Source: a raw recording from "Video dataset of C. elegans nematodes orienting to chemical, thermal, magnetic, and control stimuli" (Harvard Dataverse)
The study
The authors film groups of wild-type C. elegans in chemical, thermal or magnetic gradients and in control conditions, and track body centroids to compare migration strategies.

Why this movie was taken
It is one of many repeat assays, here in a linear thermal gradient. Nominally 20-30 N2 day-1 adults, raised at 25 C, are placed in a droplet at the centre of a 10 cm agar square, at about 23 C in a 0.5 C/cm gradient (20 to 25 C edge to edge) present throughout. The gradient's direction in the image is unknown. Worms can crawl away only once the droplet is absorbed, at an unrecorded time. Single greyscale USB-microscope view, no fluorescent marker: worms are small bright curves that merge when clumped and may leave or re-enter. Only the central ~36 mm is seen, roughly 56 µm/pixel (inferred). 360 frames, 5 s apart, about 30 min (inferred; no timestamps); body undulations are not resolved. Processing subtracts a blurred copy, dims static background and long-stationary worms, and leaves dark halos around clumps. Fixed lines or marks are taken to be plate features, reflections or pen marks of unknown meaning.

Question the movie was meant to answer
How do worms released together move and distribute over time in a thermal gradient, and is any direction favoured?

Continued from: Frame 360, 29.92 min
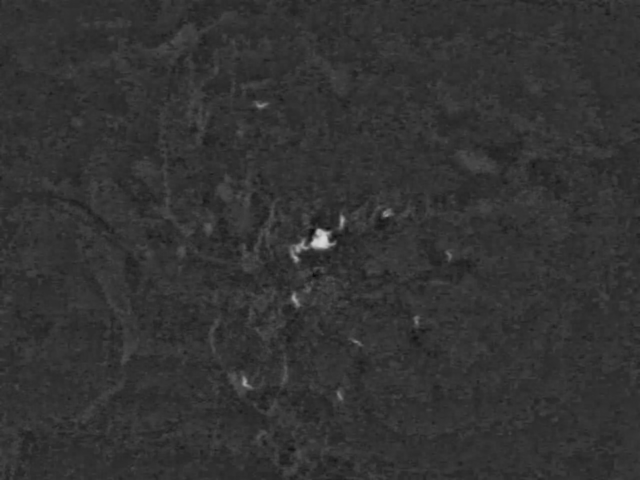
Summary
C. elegans* crawls by passing body bends along its muscles while gripping the agar. In other work, AFD-guided circuits bias runs and turns by comparing temperature with cultivation memory. Here, a few worms had left the release site at 0.00 min, but most free worms rejoined, leaving two packed clusters and two searchers by 4.00 min. Single worms still broke loose: one crossed from one cluster to the other at about 5.9 min, and others slipped out and mostly returned from about 11 to 15 min. Between 18.0 and 19.0 min both clusters unravelled into separate worms, and one crawled more than 10 mm at about 0.2 mm/s. Many then looped back, and two compact groups had re-formed by 24.67 min. The lower group broke up from about 27.6 min, some members leaving and some passing to the other cluster; at 29.92 min one cluster remained, with several searching worms around it. Failing capillary hold may explain the burst. It cannot draw worms back over millimetres, so later regathering required their own locomotion, perhaps aided by contact or group cues.

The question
The movie partly answers how the worms move and distribute, but not whether thermotaxis directs them. They alternate between clustering, release and search with frequent reversals, and most remain near the release site (4.00, 19.00, 24.67 and 29.92 min). A no-stimulus control also stays clumped for many minutes and keeps most worms near its release site, so this retention does not require a thermal gradient. More free worms lie on the lower group's side at the end, but several emerged there and their headings conflict. The 19.00 min burst is roughly radial. No favoured direction is demonstrable, though a weak bias could be missed: the gradient's orientation is unknown, few animals travelled far, worms may leave view, and even the farthest worm seen, about 14 mm out at 19.4 min, was at most 0.7 C from its start. Upward bias may also be absent below the cultivation temperature (PMC1450292). Half an hour dominated by clustering tests AFD-guided navigation poorly.

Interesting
First, worms separate and then regather, although N2 normally aggregates only transiently (PMC6522220). I am confident of the regathering but unsure of its cause; residual moisture, contact or secreted cues are possible. It is not universal: one replicate in the same kind of gradient also packs, loosens and is clumped again at the end, while another spreads without re-forming a large cluster. Comparing dry-transferred worms, npr-1 and pheromone-deficient daf-22 animals, and imaging the liquid directly, would separate these causes.

Second, both clusters unravel almost together at 18.0-19.0 min. A shared physical trigger, such as liquid soaking in, is moderately likely, but disturbance could spread between worms, and the earlier escapes show that any hold was incomplete. Varying droplet volume while recording vibration and liquid would test this; release time should follow volume if capillarity governs it.

Third, outlying worms pause, sometimes for minutes, and retrace their routes. This could reflect local search, quiescence or track-following; I am confident of the pauses but unsure whether old tracks guide them. Faster imaging of single worms on fresh versus pre-tracked agar, with isothermal controls, would test for track-following, while gentle touch during pauses would test responsiveness.

